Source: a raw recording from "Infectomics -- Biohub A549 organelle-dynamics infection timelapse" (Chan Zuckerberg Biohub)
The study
Live human lung adenocarcinoma cells (A549) carrying a fluorescent organelle reporter are filmed on a combined label-free and light-sheet microscope, to follow organelles over time with and without flavivirus infection. With this marker there are six uninfected fields (well B1) and six fields given Zika virus at MOI 5 (well B2).

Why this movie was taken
It is one uninfected control field, with no virus or vehicle added; nobody chose it for what it shows. Top panel: fluorescence, green = TOMM20 (mitochondria), magenta = mCherry viral infection sensor. From general knowledge, not the record, such sensors are anchored in the endoplasmic reticulum and move into the nucleus once cut by the viral protease. Bottom panel: label-free phase of the same field, one plane. 66 frames, 30 min apart, from 3.5 to 36 h after the other wells were infected (taking the archive's time as the first frame); 0.186 µm per pixel. Fluorescence is a projection that may not span the cells' whole depth, at gamma 0.7 and fixed contrast; the brightest parts can saturate. Bleaching, drift and focus are uncorrected. Fields of one well may overlap.

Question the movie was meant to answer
Without virus, how do the mitochondria, the sensor's brightness and location, and the cells' shape, position and number behave over this period?

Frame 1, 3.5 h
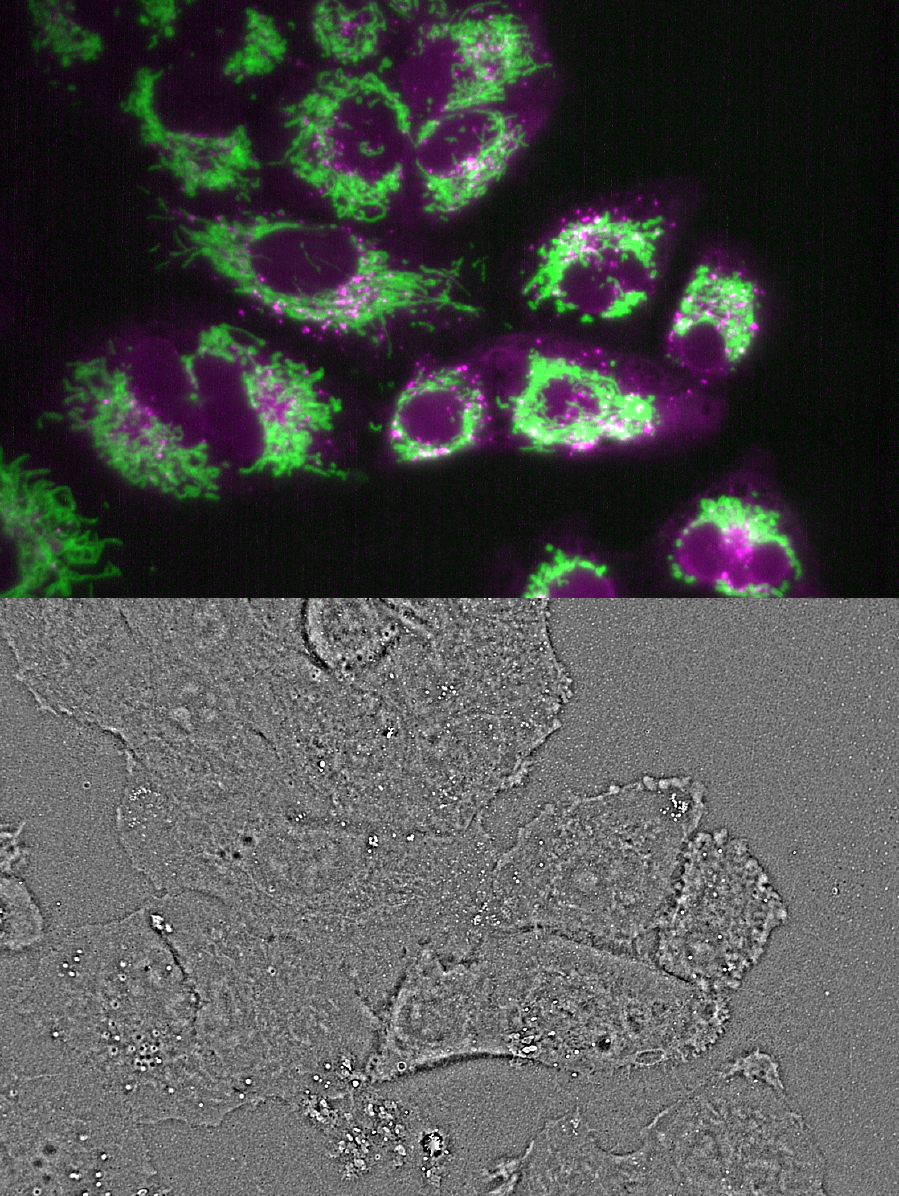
These A549 cells, an epithelial line from a lung adenocarcinoma, form a loose island with bare substrate beside it, leaving room to spread, migrate and divide. TOMM20 is an import receptor on the mitochondrial outer membrane, so its signal outlines a network that cells constantly remodel by fusion, fission and transport along microtubules. The mCherry sensor should stay outside the nucleus until a flavivirus protease cuts it. With no virus here, the movie asks how much both signals and the cells change on their own.

The cells look viable and in interphase: they are attached, phase shows thin margins and nuclei with nucleoli, and none is clearly rounded for mitosis. Broadly spread cells extend separate mitochondrial tubules toward their periphery, whereas compact cells pack theirs densely around the nucleus, where cell thickness and saturation merge them. One cell near the free edge has two nuclear profiles, so it is probably binucleate or lobed.

The sensor is already faintly visible over nuclei as well as cytoplasm, so some nuclear signal cannot by itself mean infection; it could be uncut sensor above or below the nucleus, or leaked fragments. Its bright perinuclear puncta are probably lysosomes holding acid-resistant mCherry, though no lysosomal marker tests this.

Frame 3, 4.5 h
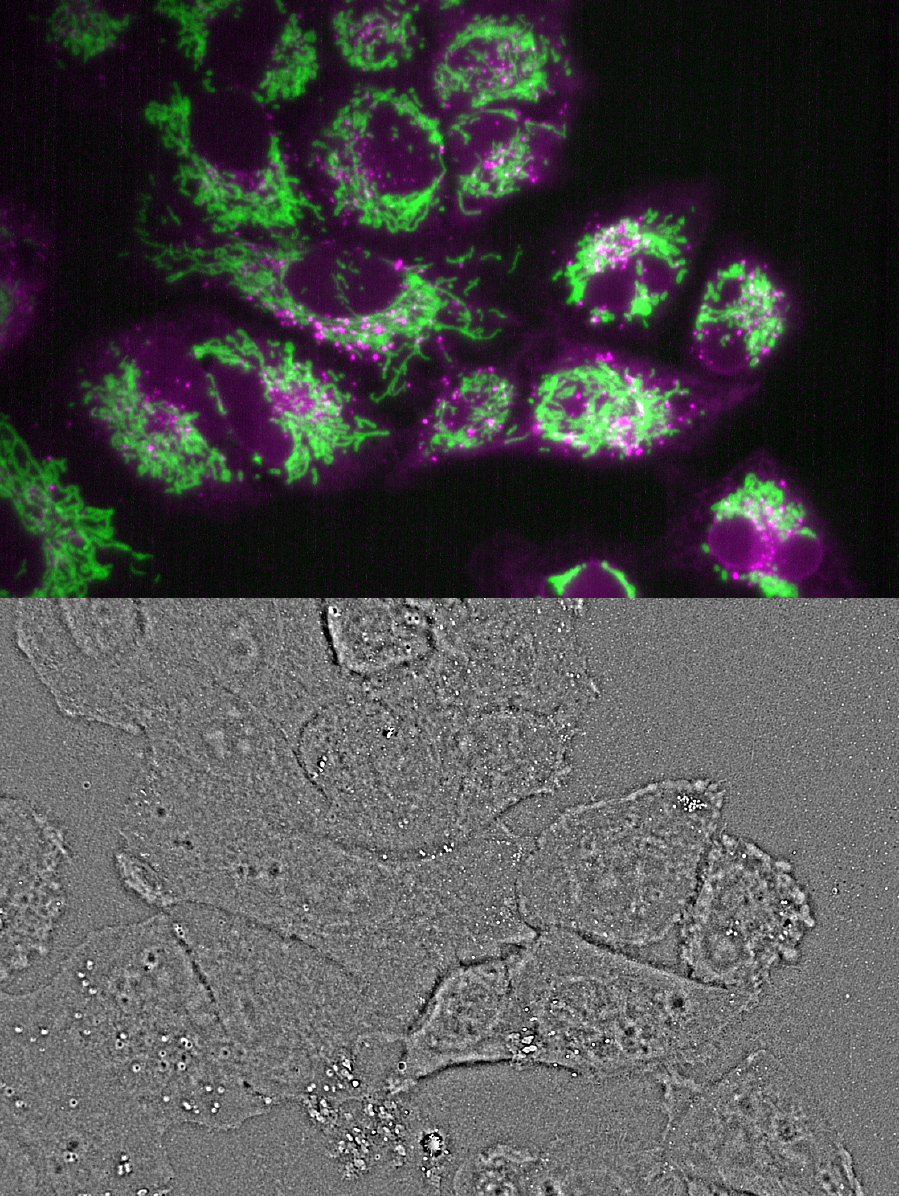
The island is migrating as a cohesive group toward the bare substrate. Most cells have moved several micrometres over the hour while specks on the substrate stayed put, so this is cell motility rather than stage drift. Neighbours keep their contacts, and their ruffled or pointed free margins are probably driven by actin protrusion and adhesion turnover. A cell is also moving in from the side opposite the gap, so cell number here can change without division. None visibly divides or dies.

Mitochondria travel with their cells and reorganize faster than the cells move. The elongated cell sends tubules well beyond its perinuclear mass, consistent with microtubule transport. By 4.0 h, the small cell's mitochondrial ring has become a mesh across its nucleus, and its neighbour's filled in too; shifts in cell height or focus could contribute.

The sensor remains cytoplasmic and punctate, and the faint signal over nuclei shows no consistent rise, as expected without viral protease.

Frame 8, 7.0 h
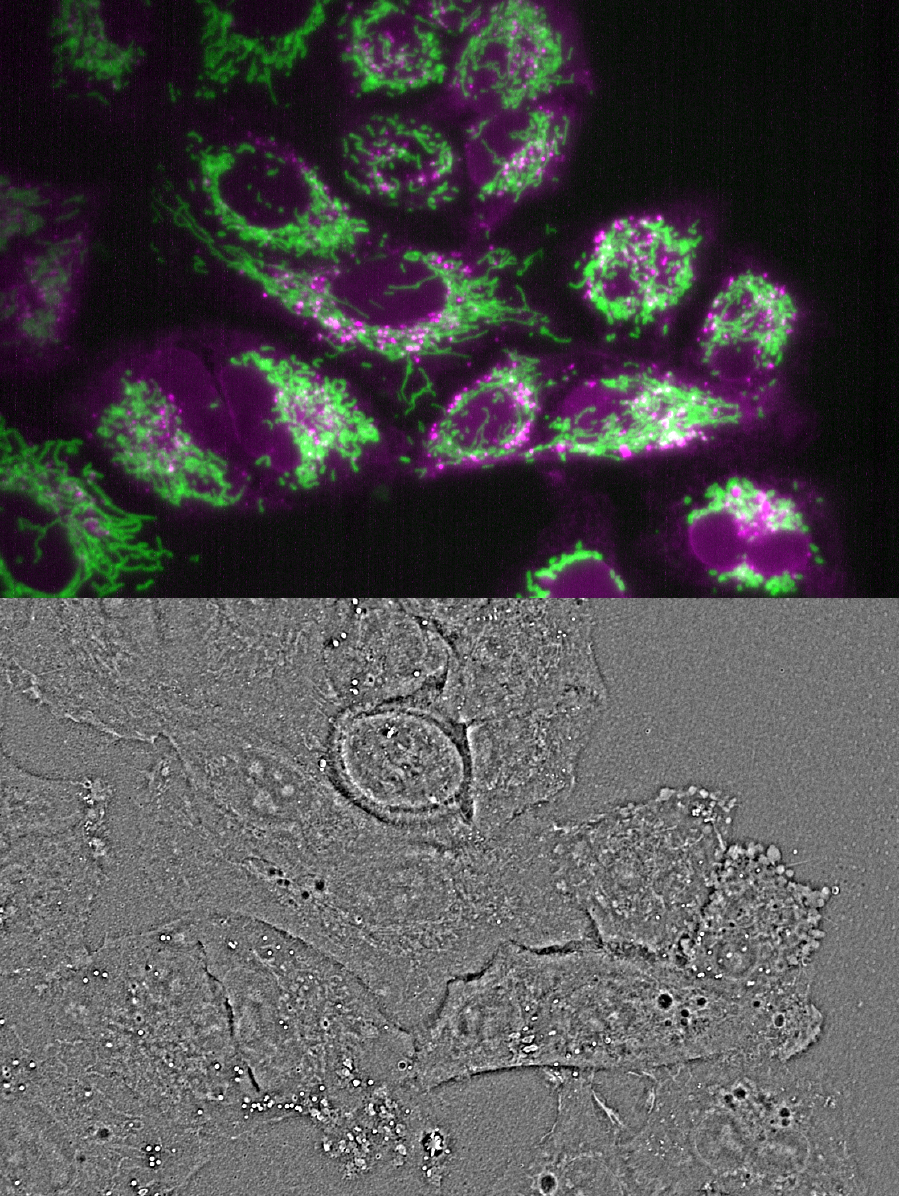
One cell inside the island rounds up abruptly between 6.5 and 7.0 h, most likely entering mitosis. Its margin, almost invisible in phase before, becomes a sharp oval rim, while its broad perinuclear mitochondrial network shrinks to a compact set of short pieces. Mitotic cells generally weaken adhesions, stiffen their actin cortex and divide mitochondria by Drp1-driven fission. Chromatin is unlabelled, so only a later split can confirm this; detachment or early death remains possible, although it shows no obvious blebs.

The elongated cell at the gap polarizes and extends about 10 µm beneath its edge neighbour. Its mitochondria shift ahead of the nucleus toward the advancing tip, probably along microtubules. The edge cell and its neighbour have beaded margins, but their mitochondria remain extended, which argues against dying. The neighbour's network, earlier capped to one side, now covers its nucleus.

The sensor still shows no consistent nuclear rise; the binucleate-looking cell's brighter nuclei were already so.

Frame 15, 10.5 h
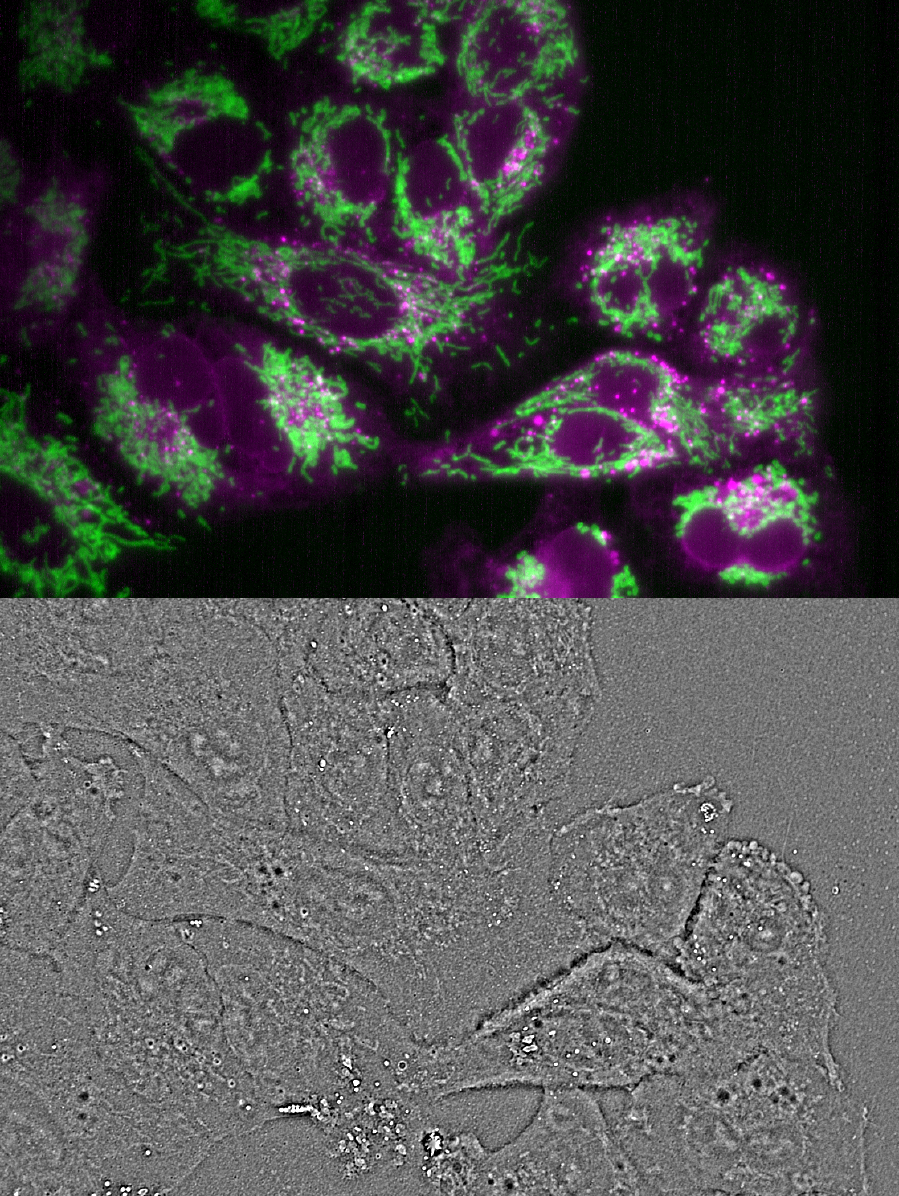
The rounded cell completes mitosis, so the earlier mitotic reading was right. By 7.5 h a cleft separates two daughters, each with its own share of mitochondria; cytokinesis is generally driven by an actomyosin ring. Respreading is slower: the daughters' phase outlines fade by 8.0 h as they flatten and readhere, and by 10.5 h their mitochondria form longer tubules around separate nuclei. Renewed fusion after mitotic fission probably contributes, as does flattening. Cell number therefore rises here by division. The daughters' nuclei are not noticeably brighter in sensor than their neighbours'.

At the gap, the small cell slides alongside the elongated one between 7.5 and 10.5 h, bringing their nuclei close together. Their networks overlap and phase does not resolve a boundary, so which owns the newly extended trailing tubules is uncertain.

The edge cell's mitochondria alternately cover and uncover its nucleus, suggesting reversible rearrangement or height changes. Its beaded margin smooths and its neighbour's becomes less pronounced, further evidence against dying.

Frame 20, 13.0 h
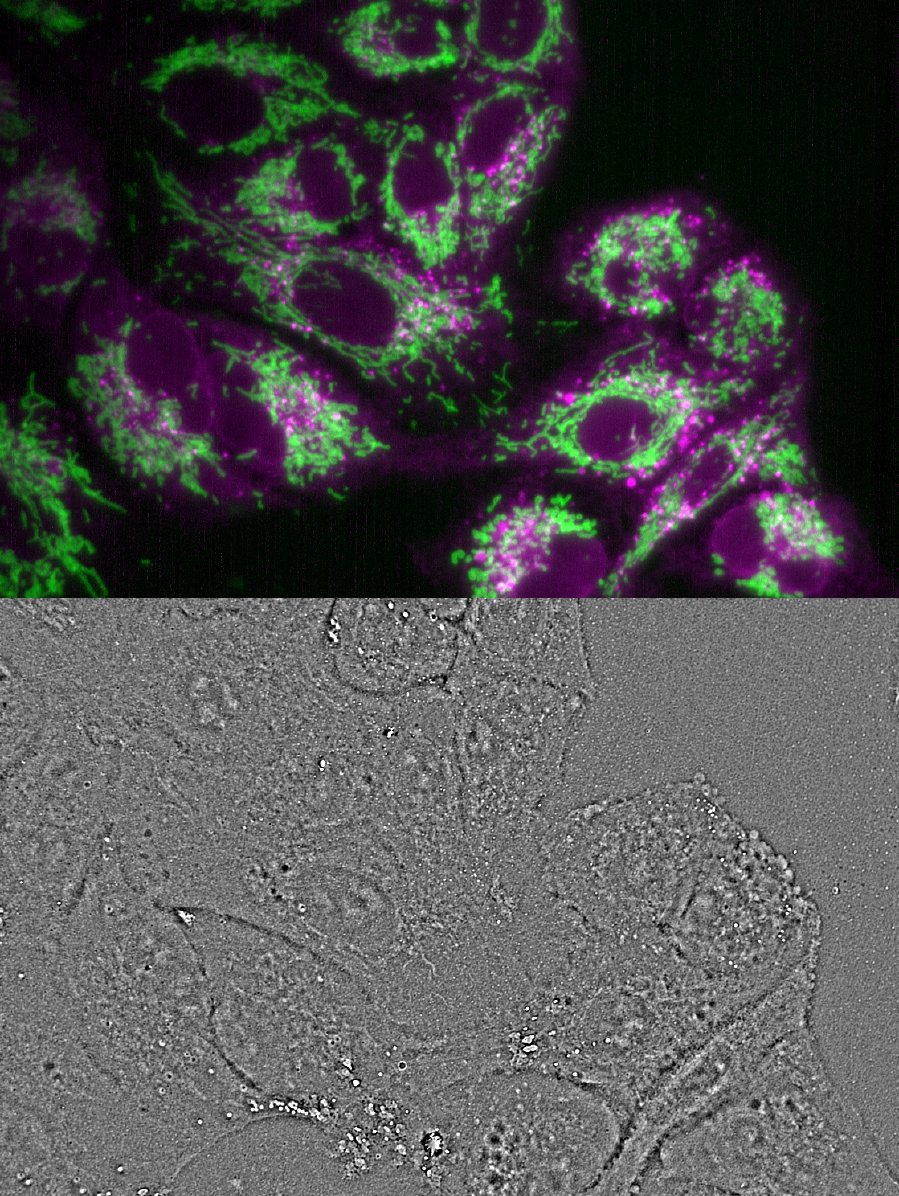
The two overlapping cells at the gap separate, resolving most of their earlier ambiguity: the trailing tubules belonged to the cell farther from the free edge, because they stay with its nucleus as the other moves away. That cell draws most of them in by 12.0 h, forming a compact ring, then sends fine tubules out again. Its partner moves nearly two nuclear lengths toward the edge and, mainly after 12.0 h, becomes a narrow spindle between its neighbours. Its mitochondria align along this new axis, probably following microtubules as actomyosin and squeezing by neighbours reshape the cell.

A neighbour spreads into the bare pocket beneath the pair, largely closing it by 11.5 h. The beaded small edge cell shows a sharp, rounded outline around 11.5–12.0 h, but this softens without division, and its mitochondria again mesh over the nucleus: probably a transient height change. Some beading persists, with no visible death.

Sensor puncta redistribute with the cytoplasm, without a consistent nuclear rise.

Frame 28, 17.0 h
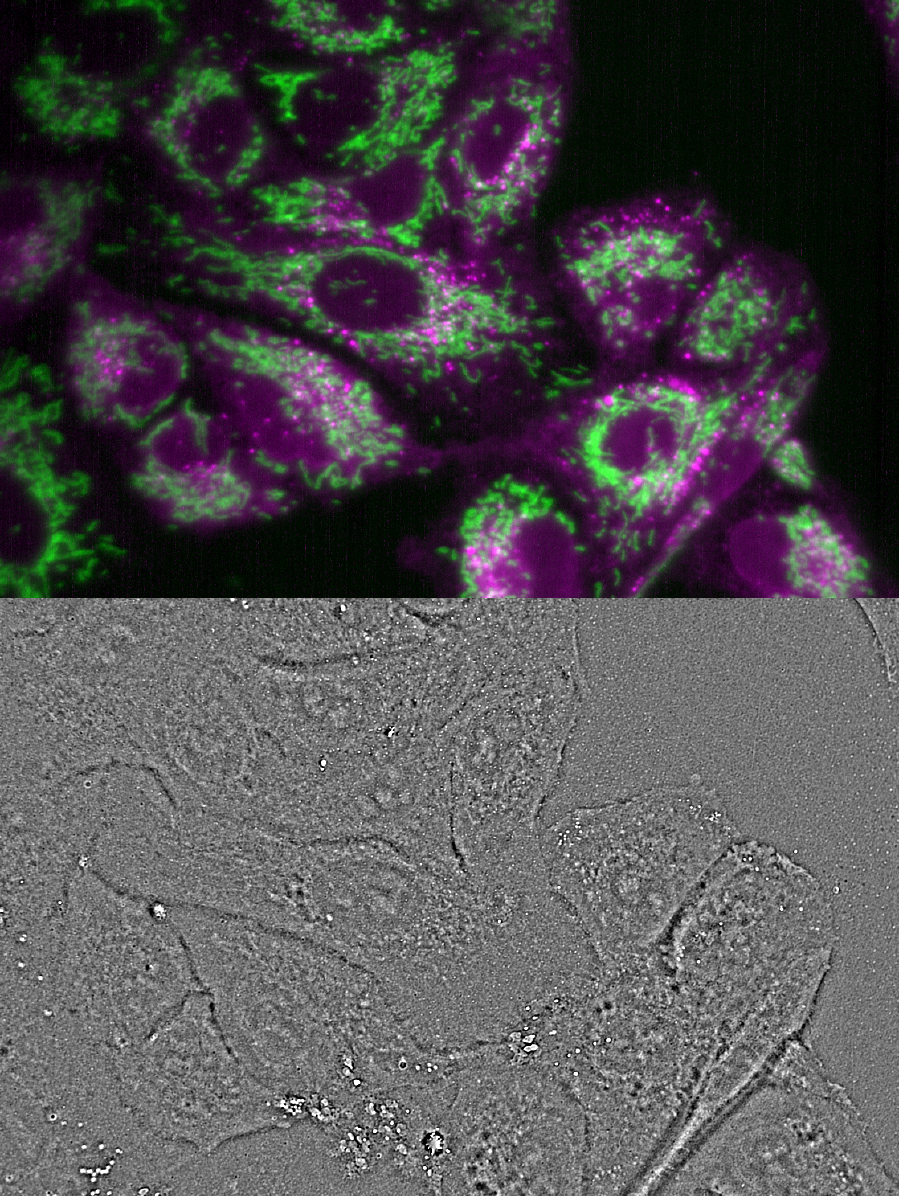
A second cell divides, one of two interior neighbours with facing nuclei beside the long-tubuled spread cell. It is flat with one large nucleus at 15.5 h. By 16.0 h it is a sharply outlined body tethered by retraction fibres, its mitochondria and sensor puncta ringing a dark core that is probably chromosomes and spindle. By 16.5 h a new border separates two already flattening daughters, so rounding and cleavage together take an hour at most, and by 17.0 h each has a distinct nucleus surrounded by mitochondria. The daughters' sensor puncta cluster centrally at 16.5 h, then spread around the nuclei. This probably reflects vesicles gathered near centrosomes in compact cells rather than protease-driven nuclear entry, and no other nucleus brightens consistently.

The ring-forming cell near the gap sends mitochondria into its thin trailing process around 13.5–14.5 h. It then withdraws them into a compact perinuclear ring, leaving the process with sensor but few mitochondria. Retraction probably reflects transport and shortening of the cell's tail. The spindle cell stays narrow.

Edge beading eases, returns by 14.5–15.0 h, then smooths again, favouring reversible blebbing or ruffling over death. Another cell appears across the gap.

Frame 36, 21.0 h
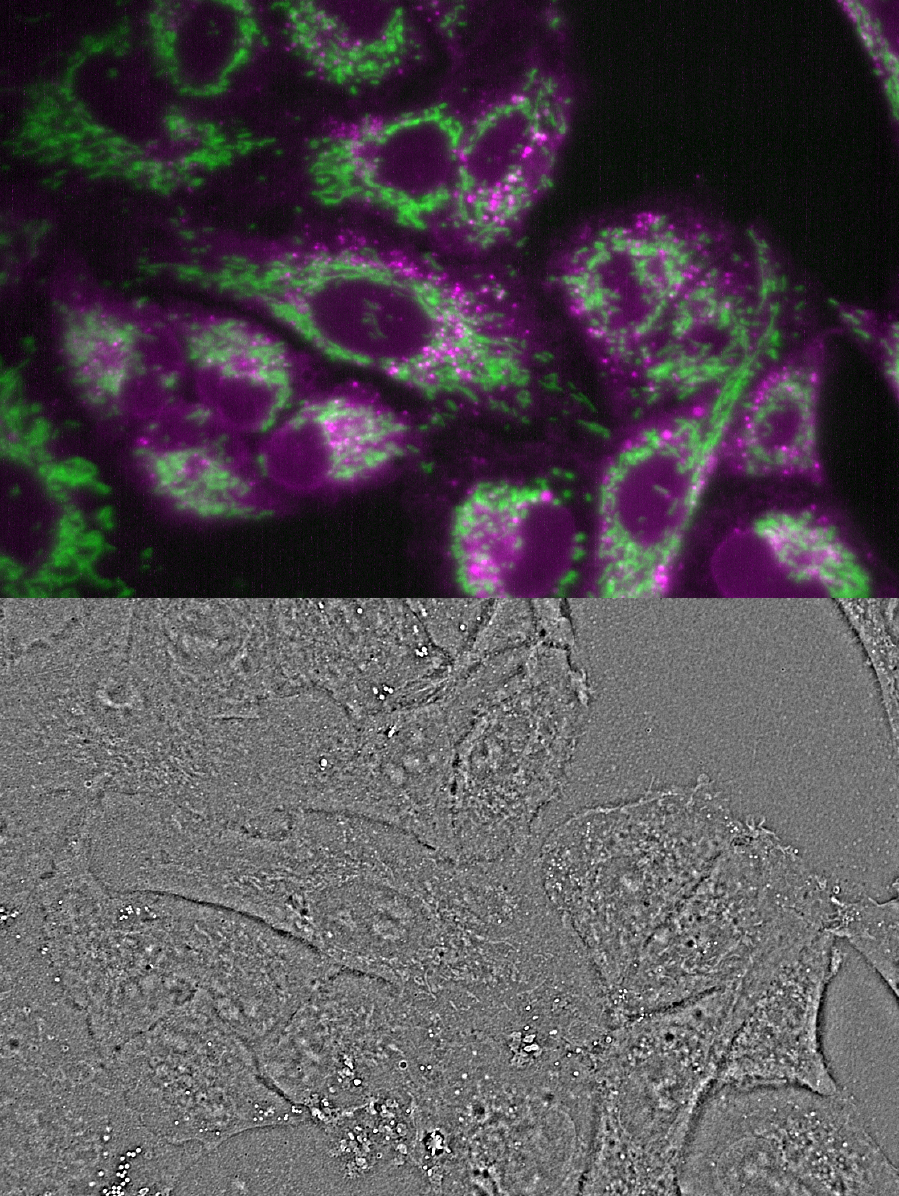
A third cell divides, this one directly beside the pair born at about 16.5 h. It is still flat at 18.0 h, but by 18.5 h it is a sharply outlined sphere whose mitochondria and sensor puncta ring a dark core, probably chromosomes and spindle excluding organelles. By 19.0 h two daughters have formed, so rounding to splitting again takes at most about an hour, whereas respreading is still under way at 21.0 h. In the resulting four-cell cluster, mitochondria are mostly capped to one side of each nucleus. Sensor puncta again gather centrally in the new daughters; at 21.0 h one daughter nucleus looks fairly bright, but no more than some undivided neighbours' nuclei. The sensor image also steps up field-wide at 18.5 h, including over bare substrate, an imaging change rather than a cell response.

At the gap, the spindle cell probably shortens into a compact triangular cell, while a long mitochondrial bundle stretches past it from the former ring-forming cell, though overlap leaves ownership uncertain. A cell from across the gap extends a pointed tip to the island's edge, apparently making contact, so the gap narrows from both sides.

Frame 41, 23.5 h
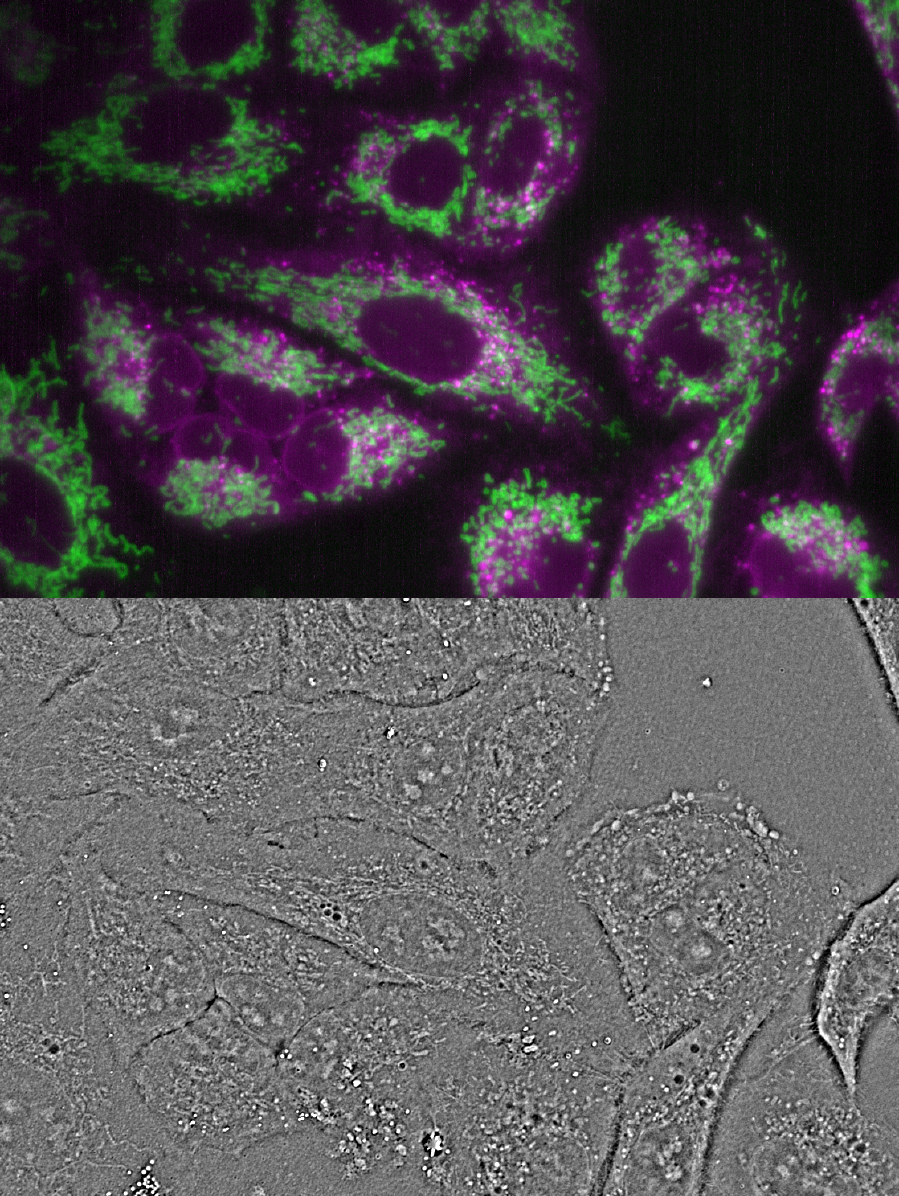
The small triangular cell leaves the island, moving about 17 µm in 2.5 h toward the cells across the gap. At 21.5–22.0 h it stretches that way while still touching its neighbours, and by 23.5 h it has a curved, sharply outlined body and a tapering tail. Traction at its front probably pulls the rear adhesions loose, so contact here is not permanent.

The long mitochondrial bundle stays continuous with the perinuclear network of the elongated cell behind, even as that nucleus shifts about 10 µm away from the edge. This largely settles its ownership. The two beaded edge cells now pack into what looks like a single outline with two clear nuclei, each with its own mitochondrial basket. The border between them is plain at 21.0 h and only faintly traceable by 23.5 h, so they are more likely two tightly apposed or overlapping cells than one binucleate cell.

In the four-cell cluster, mitochondria remain capped outward from central nuclei. Thin sensor rims outline these nuclei, as they did the parent cells' nuclei, fitting uncut sensor in the nuclear envelope, and the earlier bright daughter nucleus is no longer conspicuous. No division or death is visible.

